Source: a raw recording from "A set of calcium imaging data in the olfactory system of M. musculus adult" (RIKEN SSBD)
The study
In vivo two-photon GCaMP imaging at several stages of the adult mouse olfactory system (sensory neurons, their axon terminals, mitral/tufted cells), comparing activity during nasal airflow and during odors at several dilutions.

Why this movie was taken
It is one trial of a series pairing two odors (guaiacol 1:1000, acetophenone 1:100) with periodic or continuous nasal airflow. This one is guaiacol with periodic airflow, one artificial sniff per 0.6 s; odor, dilution and airflow are inferred from file labels, the sniff rate also from the series' signals. The cells are olfactory bulb mitral/tufted cells, inferred to be dendrites in glomeruli; GCaMP variant not recorded. Both panels show the same 509 x 24 µm strip, 0.66 µm per pixel. Top: gray fluorescence, lightly smoothed. Bottom: dF/F against the mean of 47-52 s, blurred by 4 µm: black no change, red +30%, yellow +80%, white +150% or more, blue -25%, cyan -50%. 207 frames, 0.106 s apart, each the mean of 3 scans, cover 47.0-68.8 s of a 76 s recording. Stimulus times are not recorded; odor onset near 54 s is inferred from sampled trials. No motion or bleaching correction; detector offset not subtracted. Not chosen for its content; may be uneventful.

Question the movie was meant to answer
Does fluorescence along the strip change over the trial with odor or airflow, and if so where, when and in which direction?

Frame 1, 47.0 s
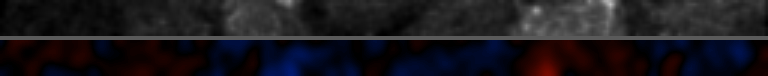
The strip probably crosses several olfactory bulb glomeruli, where mitral and tufted cells spread the dendritic tufts that carry GCaMP. In mouse, each glomerulus gathers axons from sensory neurons expressing one receptor type. Their glutamate depolarises the tufts, and calcium enters through voltage-gated channels and NMDA receptors, while periglomerular and granule cells restrain firing. From other work, airflow alone can drive this pathway, because many sensory neurons respond to mechanical force as well as odor, so tuft calcium can follow each sniff. Here guaiacol will be added to a 0.6 s sniff rhythm, testing which glomeruli it excites, suppresses or leaves following the airflow.

At this moment the cells are in the pre-odor baseline. Two rounded, brighter territories, probably glomerular tufts, stand out from dimmer neuropil; the brightest holds small intense spots that could be thick dendrites or cell bodies. Resting brightness reflects GCaMP expression and focus as well as calcium, so it does not rank activity. The brightest glomerulus sits modestly above its own baseline mean, while the dimmer one and the neuropil between them sit slightly below. These small, opposite deviations could be different phases of airflow-driven calcium, or noise and slight tissue motion; one frame cannot separate them.

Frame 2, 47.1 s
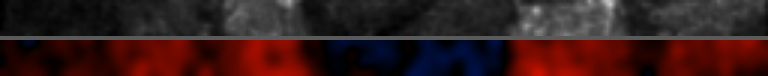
Tufts in several glomeruli gain calcium together within about 0.1 s, before the inferred odor onset, probably because an artificial sniff has just driven their sensory axons. Both bright glomeruli rise to roughly 15-25% above their baseline means, as do dimmer neuropil next to the first and the territory beyond the brightest one, so more glomeruli are probably present than the two noted earlier. A shared, fast rise fits synchronous glutamate release from mechanically sensitive axons, amplified within each glomerulus by coupled mitral and tufted dendrites.

The broad region between the two bright glomeruli stays near or slightly below baseline, with a sharp border at the brightest one. Its inputs may be less airflow-sensitive, or inhibition may hold it down. This patchiness argues against a uniform brightness artifact, though brief tissue motion remains possible; recurrence every 0.6 s would support sniff locking. The earlier opposite deviations no longer suggest that the two bright glomeruli follow different phases.

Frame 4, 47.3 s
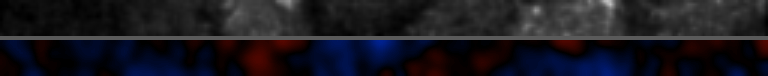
Calcium in the responding tufts stays high for about 0.2 s, then falls back together between 47.2 and 47.3 s, as expected if the sniff-driven volley of glutamate has ended. Both bright glomeruli were still about 15-20% above their baseline means at 47.2 s. The brightest is now slightly below its mean, while the other keeps a small remnant. Dips below the mean need not be inhibition, because a baseline averaged over whole sniff cycles sits above the troughs.

Calcium buffering and extrusion probably clear the tufts once input stops, perhaps helped by periglomerular GABA cutting release from the axons. The tufts lose roughly 15 to 17 percentage points in about 0.1 s, and crossing the mean does not show that they have emptied. Such a fall would be quick for the slower GCaMPs, and the bright spots hold their lateral positions, so a brief shift in focus remains a rival explanation. The territory between the bright glomeruli joins neither the rise nor the fall, which supports its weak coupling to this input.

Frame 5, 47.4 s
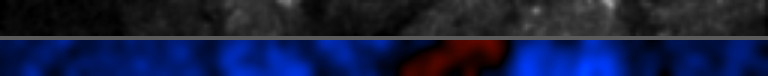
Most tufts reach a deeper calcium trough, while a neighbouring territory gains calcium in opposite phase. The brightest glomerulus drops to almost 20% below its mean, the other bright one to about 15% below, and dimmer neuropil also dips, as expected late in a sniff cycle once glutamate release has stopped. Against this decline, dendrites just beside the brightest glomerulus rise by about 5% on average, and by up to 12% in places, up to a sharp border between the two.

This patch is about 70 µm wide, a plausible size for a mouse glomerulus, so it is probably a separate one whose input arrives later or whose cells are released from inhibition as their neighbours fall silent. The 47.3 s note's reading of weak coupling therefore no longer holds for this part of the middle territory. A focus shift could also dim most of the strip while brightening one structure; repetition at the same sniff phase would favour neural timing, though airflow-locked motion would also need excluding.

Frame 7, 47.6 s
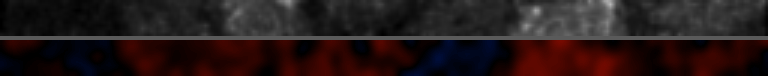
Most tufts refill with calcium together, probably as the next artificial sniff drives another burst of glutamate from their sensory axons. After staying in the trough through 47.5 s, when the brightest glomerulus had only begun to recover, both bright glomeruli climb above their means within about 0.1 s, the brightest to about +10% and the other to about +5%. This comes about 0.5 s after the previous rise, which fits the 0.6 s sniff rhythm given the frame interval.

The out-of-phase territory again opposes them: it returned to about its mean by 47.5 s and is now slightly below it. Because it lost calcium while its neighbours were still low, release from their inhibition explains its timing less well than a delayed input that has now ended. Neuropil on the far side of this territory joins the rise, so the opposite phase belongs to this patch rather than to the whole middle region. One repeat supports sniff locking, but airflow-locked tissue motion could give the same pattern.

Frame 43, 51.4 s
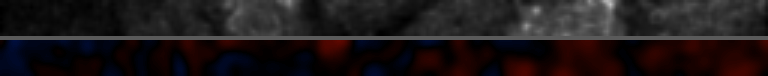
The tufts remain in the same pre-odor state after about six more sniffs, so the airflow-linked rhythm is stable, with no sign yet of a guaiacol response. Both bright glomeruli still swing between roughly 20% above and 20% below their means and back in about 0.6 s, while most surrounding neuropil follows with swings of only about 5-10% either way. The bright glomeruli now sit near their means, falling from a peak.

The patch beside the brightest glomerulus still opposes them, gaining about 5% as they empty and dipping as they refill. Its repeated opposite timing makes random noise unlikely and supports a separate glomerulus with delayed input, or lateral inhibition that alternates with its neighbours. Similar swings early and late in the baseline suggest little adaptation of sensory drive or loss of signal. The fall still takes only 0.2-0.3 s, and fine bright spots fade with the tufts, so airflow-locked focus movement remains a serious rival that repetition alone cannot exclude.

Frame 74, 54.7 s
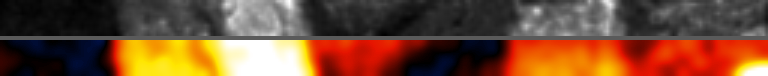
Guaiacol has probably reached the sensory epithelium, and several glomeruli now take up far more calcium than airflow ever produced. The usual rhythm persists to a trough at 54.5 s, when a small structure at the strip's end, beyond the brightest glomerulus, lights up first. By 54.6 s the dimmer of the two bright glomeruli has passed +50%, and it now reaches at least +150%. A sharply bordered territory about 70 µm wide on its outer side, probably another glomerulus, reaches about +80%.

The brightest glomerulus was still in its trough at 54.6 s and is now near +50%. It led the rise at 54.2 s, so odor has reversed the order, perhaps because its receptors bind guaiacol more weakly or inhibition delays it. The outermost neuropil and the opposite-phase patch stay near or slightly below baseline. Such large, staggered, selective gains make focus movement an unlikely cause here, though it may still contribute to the airflow swings.

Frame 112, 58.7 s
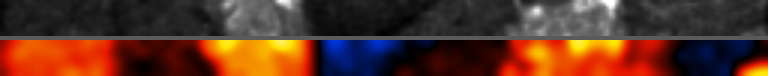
Guaiacol now drives a sustained but redistributed response, with sniff pulses riding on raised calcium. Both bright glomeruli empty only to about +45% between sniffs and refill beyond +100%. Odor-driven glutamate release, with GCaMP's slow decay, probably outlasts each sniff. The brightest glomerulus again leads the other, on average by only about 0.04 s, so its lag at onset was temporary, which weakens the 54.7 s note's idea that its receptors bind guaiacol more weakly.

The outermost neuropil, silent at onset, has been recruited and stays about 25-50% above its mean, highest as the bright glomeruli empty. It is probably another glomerulus with late or weaker input, or cells rebounding from inhibition. Its neighbour, near +80% at onset, now swings only between about 0 and +35%, and the territory beyond the brightest glomerulus has also faded to peaks near +25%, suggesting receptor adaptation or growing inhibition. Dendrites just beyond the dimmer bright glomerulus's inner border gained up to 45% at onset but soon fell back to their pre-odor range of about ±10%. Early adaptation or inhibition could have cut their response short, but they are not clearly suppressed below baseline.

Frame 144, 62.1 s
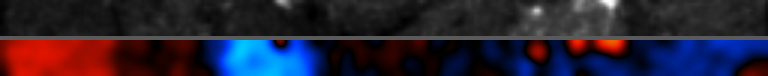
The bright glomeruli have moved from odor excitation into deep suppression, probably because guaiacol delivery has ended, although its offset time is unrecorded. Their last large pulse came near 60.2 s, and both fell below their means by about 61.0 s. The dimmer one now stays roughly 40% below its mean, lower than its baseline troughs, and its sniff swing has shrunk from nearly 40% to about 3%. The brightest still cycles, between about -30% and -10% outside its bright spots. The outer neighbour keeps nearly its full airflow pulse, so airflow has not stopped. Focus movement large enough to cause the dimmer glomerulus's earlier swings should still modulate its remaining fluorescence, so most of that earlier rhythm was probably calcium. Adapted sensory neurons may no longer respond to airflow; in other work, odor and mechanical responses share the cAMP cascade [PMC12506969]. Lingering inhibition or afterhyperpolarization could add to this.

Within both, small bright spots keep more calcium than their surroundings, perhaps because thick dendrites or somata clear it more slowly, though focus drift could contribute. Dendrites beside the dimmer glomerulus's inner border stay near their mean, as they did while it was excited, so they give little sign of lateral suppression. The outermost neuropil holds about +20 to +35% with only weak pulsing, so brief rebound was a poor explanation; persistent input, disinhibition or drift remain possible.

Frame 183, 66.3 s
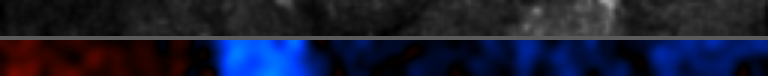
The airflow rhythm is partly returning after guaiacol, but unevenly. The brightest glomerulus again fills and empties with each sniff, from about -30% to -5%, a swing slightly wider than at 62.1 s but still smaller and lower than in baseline. The dimmer one, among those driven hardest at odor onset, remains deeply suppressed at about -30 to -40%, with only a weak pulse. This ordering fits receptor-specific adaptation of its sensory neurons, probably with lingering presynaptic inhibition; bleaching alone would hardly respect such sharp borders.

The small spots in both glomeruli have lost their raised calcium while keeping their positions, supporting slow clearance from thick dendrites or somata. The patch beside the brightest glomerulus still rises by about 5% as its neighbours empty, so its opposite timing survived the odor. Its swing is no smaller than before odor although both neighbours pulse less, so alternating inhibition from these two explains it less well than a delayed input of its own or motion. The outermost neuropil has relaxed to about +5 to +15% and is also highest in that phase, suggesting its odor-linked elevation is fading, though slow drift remains possible.

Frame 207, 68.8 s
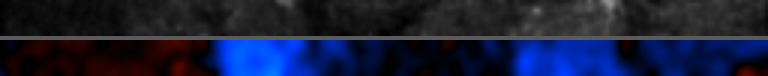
Airflow drive is recovering glomerulus by glomerulus, but the glomeruli excited most strongly by guaiacol have not returned to baseline by the movie's end. The brightest swings from about -33% to -10%, a little over half its pre-odor amplitude, and has just passed its peak; its mean, still about 20% low, shows no recovery since 62.1 s. The dimmer one refills from about -37% to -21%, a swing of about 15% that was only 3% at 62.1 s, so its suppression is lifting slowly.

Its outer neighbour, strongly excited only at odor onset, now pulses from about -12% to +12%, its full pre-odor swing. Such different recovery across a shared border favours glomerulus-specific adaptation or presynaptic inhibition over general bleaching or loss of airflow. The small structure at the strip's end, first to respond to odor, also pulses again, to about +15%, while the territory between it and the brightest glomerulus stays about 10% below its mean.

The outermost neuropil is back within several percent of its mean, which makes steady drift less likely, but it has not regained a clear airflow pulse. The patch beside the brightest glomerulus keeps its opposite timing, by about 5% either way; airflow-locked motion remains possible there.

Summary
Sensory axons carrying one receptor type converge on each glomerulus, and their glutamate fills mitral and tufted dendrites with calcium while local inhibition shapes the response. The strip probably crosses several such glomeruli. From 47.0 to about 54.5 s, most territories filled and emptied together about every 0.6 s, as expected if each artificial sniff excites airflow-sensitive axons; one patch beside the brightest glomerulus ran in opposite phase.

From 54.5 s guaiacol probably arrived. A small structure at the strip's end rose first, and the dimmer bright glomerulus reached about +150%, the top of the scale, by 54.7 s. The brightest followed, and at 58.7 s both pulsed on raised calcium. The outermost neuropil stepped up at about 54.9 s, strengthened until about 60.5 s, then decayed to baseline by about 67-68 s. By about 61 s both bright glomeruli lay below baseline. Airflow pulses then returned unevenly: by 68.8 s the brightest had regained a little over half its pre-odor swing around a lowered mean, and the dimmer about 40% of its own around a still lower one.

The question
Fluorescence clearly changes along the strip with both airflow and odor. With airflow, the bright glomeruli swing by about 20% either side of their means each sniff and most neuropil by 5-10% (47.1, 47.4, 51.4 s), except the opposing patch. In companion trials with continuous airflow this pre-odor rhythm almost vanished, from nearly 40% to about 2% in the brightest glomerulus, so it depends on pulsed airflow. With odor, calcium rises at 54.5-54.9 s in the bright glomeruli, their selected neighbours and the outermost neuropil (54.7, 58.7 s); dendrites beyond the dimmer glomerulus's inner border rise only briefly. A second guaiacol trial repeated this pattern. Acetophenone instead excited the dimmer glomerulus but slightly lowered the brightest. Afterwards the dimmer one falls to about -40% and the brightest to about -20% on average (62.1-68.8 s). Odor timing is still inferred and there is no blank trial; the unsubtracted offset makes percentages approximate.

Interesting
1. The two bright glomeruli, strongly excited by guaiacol, were suppressed for at least 7 s, and their airflow pulses shrank while the outer neighbour kept nearly its full pulse. After acetophenone, only the dimmer of the two lost its airflow pulse; the brightest, not excited, kept most of its own. Suppression of these two thus follows which was excited, and neither lost airflow nor tissue motion explains it well. Receptor adaptation, presynaptic inhibition or afterhyperpolarization could each cause this. In other work, glomeruli excited by odor were also suppressed after it ended, and sensory neuron inhibition seemed unlikely to be the sole cause [PMC13066794], whereas weaker responses after 30 s of odor were traced to the sensory neurons [PMC4585128]. I am confident of the pattern, not the mechanism. Imaging axon terminals and tufts together, with GABA-B receptors blocked, would help.

2. The outermost neuropil rose abruptly but shortly after the others, kept building and took about 6 s to decay. Its step, and its repetition in the second guaiacol trial, make slow drift an unlikely cause, while its fast, strong response to acetophenone suggests another glomerulus. It may have weaker affinity for guaiacol or slower odor clearance at its receptors; I am fairly sure it is neural. A dilution series with measured odor timing would test this.

3. The opposing patch kept its airflow phase before and after odor, and its swing did not shrink when both bright glomeruli pulsed less. Inhibition from those two alone therefore fits poorly; delayed input, inhibition from elsewhere or airflow-locked focus movement remain, and I am unsure. An inert red fluorophore imaged alongside GCaMP, and changed sniff rates, would separate these.

